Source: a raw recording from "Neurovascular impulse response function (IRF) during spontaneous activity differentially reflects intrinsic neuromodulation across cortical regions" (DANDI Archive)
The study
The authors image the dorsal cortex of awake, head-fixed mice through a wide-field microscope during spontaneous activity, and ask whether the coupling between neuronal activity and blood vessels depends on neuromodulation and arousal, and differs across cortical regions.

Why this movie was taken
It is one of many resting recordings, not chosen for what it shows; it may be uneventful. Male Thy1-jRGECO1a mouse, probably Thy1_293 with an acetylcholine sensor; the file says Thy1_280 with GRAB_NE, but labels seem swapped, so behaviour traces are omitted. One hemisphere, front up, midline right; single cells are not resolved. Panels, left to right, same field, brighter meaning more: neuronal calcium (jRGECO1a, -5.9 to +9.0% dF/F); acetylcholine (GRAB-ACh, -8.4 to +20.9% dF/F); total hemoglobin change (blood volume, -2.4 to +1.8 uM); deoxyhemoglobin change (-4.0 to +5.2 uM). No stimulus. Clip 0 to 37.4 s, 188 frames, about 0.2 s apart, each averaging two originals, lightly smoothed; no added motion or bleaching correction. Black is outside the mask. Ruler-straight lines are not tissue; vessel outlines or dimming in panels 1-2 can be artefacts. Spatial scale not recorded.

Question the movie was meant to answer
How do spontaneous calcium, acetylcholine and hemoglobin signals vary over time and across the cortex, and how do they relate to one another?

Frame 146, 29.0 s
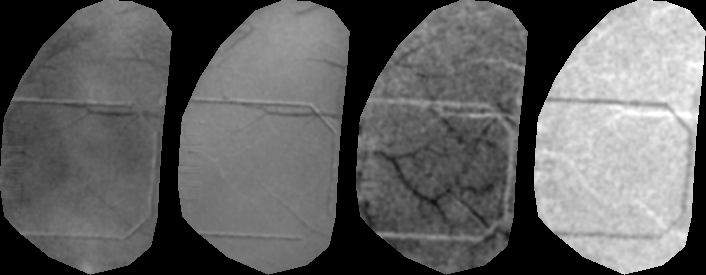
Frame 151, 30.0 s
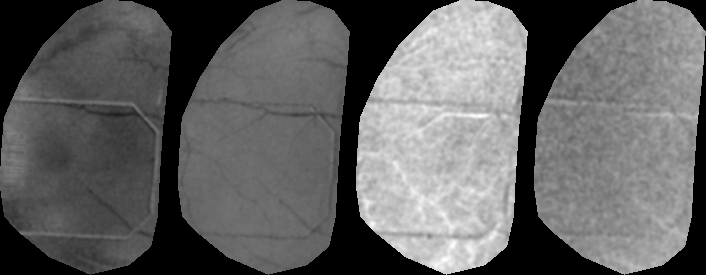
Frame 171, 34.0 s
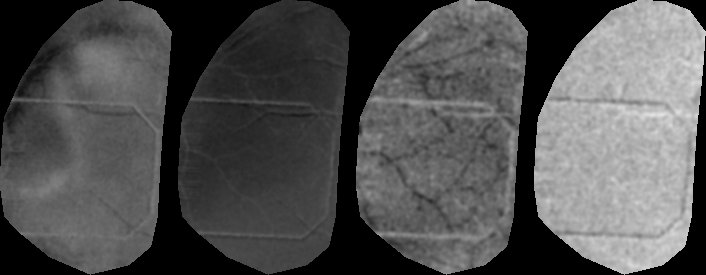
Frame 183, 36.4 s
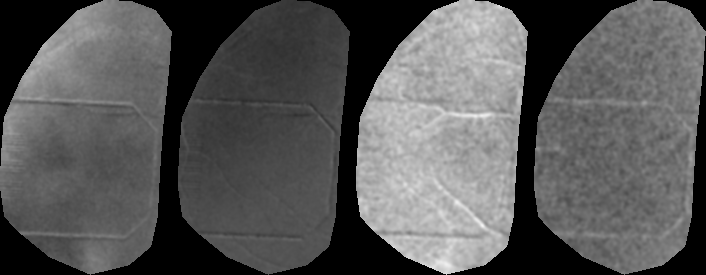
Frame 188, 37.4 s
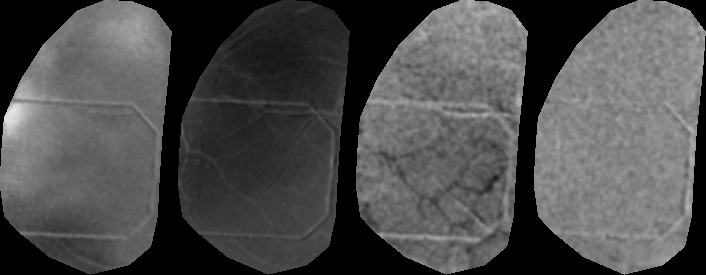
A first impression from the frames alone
A silent lateral territory outlined by an active rim becomes the site of a burst 1.2 s later. Seen: at 34.0 s calcium is low in a rounded lateral area bounded by a thin brighter rim, and at 35.2 s a compact strong burst fills much of the same area. The shape does not follow the vessels marked in the hemoglobin panels. Established: cortex in low-arousal states can alternate between silent and active states, and silence can favour a strong rebound. Inference: a map-like territory, perhaps a sensory field, may switch as a unit, with the rim being neighbouring tissue released from inhibition or an inward-moving front. The notes report alternating states but do not explain the rim.

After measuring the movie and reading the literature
Quiet cortical patch between two local activity bursts
Once in this resting mouse, a patch of side cortex was active, fell quiet for under a second and then fired a strong brief burst, but it was the only one of six bursts in that patch to follow so deep a silence, and bursts across six recordings did not follow silence more often than chance.

What could not be tested comes first: arousal state, somatosensory identity and mechanism, because LFP, usable behaviour traces and an atlas are missing, and the source paper was not found in the open collection.

The first reader saw, at 34.0 s, a quiet patch of lateral cortex with a bright rim, then a burst there at 35.2 s. That event is real. The patch lies 1.2-1.7 % dF/F below the hemisphere in frames 171-172, well above noise, and survives regression on both hemoglobin signals. Of the pixels that burst in frame 177, 78 % had been silent in 171.

It is one event. Of six bursts in this patch in the main movie, only this one followed so deep a silence; in the mouse's other movie none of eight did. Nor was the patch waiting in silence: it had been bright at 33.4 s, and went quiet again after the burst.

The rim is not an outline drawn by the silence. Its strong part is a posteromedial band, already there at the same strength before the patch went quiet, and the rim almost vanishes anteriorly. Many other frames show equal or greater rim contrast, and only one of eight silences in the patch had a bright border. Activity did reappear on that side first, in frames 173-175, but unsteadily, and over the whole movie the band does not lead the centre (r = -0.04 to -0.16). I therefore withdraw the border strip as a likely seed.

The reader's own refutation test was whether bursts follow local silence more often than chance. In none of six movies from four mice do they: 119 of 353 bursts did, no movie exceeding surrogates with the same spectrum and spatial covariance (lenient version). Two movies had fewer than expected. The test would have found an effect in half of all bursts, but not reliably in a quarter, so a rarer rebound stays open. In favour of rebound, this burst was the patch's largest; an uncorrected comparison in one other mouse also leaned that way (42 of 59 vs 35).

Could processing have made it? The clip is 37 s of a ten-minute run and the event was picked by eye. Pairs of frames are averaged to 0.2 s, so the path from 173 to 177 is undersampled. Wide-field light blurs depth and edges. "Silent" is relative to a floating baseline; median subtraction did not create the dip, which is also present in raw dF/F. A whole-field jump accompanies frame 177.

Ordinary local waxing and waning explains this best. Local complex waves in awake mouse cortex are known (PMC10015011), as is independent low-frequency activity in quiet sensory cortex (PMC6331430).

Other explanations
1) Silence-driven rebound of a territory switching as a unit. For: 78 % of burst pixels were silent, and the largest patch burst followed the deepest silence. Against: 1 of 6 patch bursts; 0 of 6 movies above chance, with main and other6 below the surrogate range; patch and burst differ in extent; activity appeared on one side first. 0.1.
2) Rim released from lateral inhibition by the silence. Against: strong rim predates the silence and is nearly absent anteriorly; bright border in 1 of 8 main silences; centre and band uncorrelated at lag 0 (0.05). 0.05.
3) Border strip as a seed for the burst. For: the order in frames 173-175. Against: band mean above 1 SD in the 0.8 s before only 1 of 6 main bursts; band leading centre gives r = -0.04 to -0.16 in main. In the other movie of the mouse the band was above 1 SD before 4 of 8 bursts, but correlations are positive in both directions (0.20-0.47), as slow shared drift would give. 0.05.
4) Outgoing front of the frame-168 burst leaves the rim. For: the dark area follows that burst. Against: the band is stationary from 167 to 172. 0.1 as a contribution.
5) Hemodynamic, motion or frame-level artefact. Against: survives regression, no duplicates. For: frame 177 carries a whole-field jump of 2.6 % (4th largest of 187) and the burst is gone at 178, fast though compatible in order with a 110-180 ms half-decay; local burst survives median subtraction. 0.03.

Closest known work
Nearest: PMC10015011 (opened, passages), voltage imaging of waking and awake mouse cortex: local source, sink and saddle waves increase with wakefulness, with local phase speeds peaking near 3 mm/s. Same: local, slowly spreading, complex patterns in awake cortex. Differs: voltage, no rim or silence-before-burst test. Left as new: only one untested sequence, and a null result on silence before bursts in 6 short clips.
PMC6331430 (opened, passages): review; large low-frequency fluctuations in barrel cortex in quiet wakefulness, with deactivation independent between areas. Differs: membrane potential and LFP, not maps of one patch.
PMC8055070 (opened, passages): delta waves; sources favour primary somatosensory cortex. Differs: anesthesia.
PMC9722264 (opened, passages): calcium bursts alternating with silence, refractory periods after slow waves. Differs: slow-wave state mainly under isoflurane, about 0.1 Hz.
PMC8385384 (opened, passages): optic-flow method for fronts. PMC3928052 (spontaneous motifs): tried, not available. PMC6181368 (opened, passages): sensor kinetics.

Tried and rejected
Concentric inward front (angle-resolved kymograph: one-sided, unsteady). Rim contrast against all frames (unexceptional). Block-wise bursts vs baseline: pre-burst silence was below the any-time rate in 5 of 6 movies (main 8 vs 29 %) but above it in other2 (31 vs 27 %), matched by phase surrogates. Raw blobs vs random times: main 11 of 41 (22.6 expected), other3 4 of 28 (12.5), other5 10 of 27 (14.1), other4 25 vs 24.8, but other2 42 of 59 vs 35.0; other6 cut off in output; confounded by slow trends. High-passed lenient test vs surrogates: 291 of 353, inside the 95 % range in all six (other6 at its lower edge), but near ceiling at about 0.8, so rerun strictly: none above; main and other6 below range. The strict test scores frame 177 as silent before (-1.63 SD), so it finds the known case. Power: dips injected before 50 % of bursts exceeded the range in 6 of 6 movies, before 25 % in only 2 of 6. Post-burst silence was not above chance either (main 0.80 vs 0.76), so no refractory rule is claimed. Border-seed idea tested in a check and downgraded.

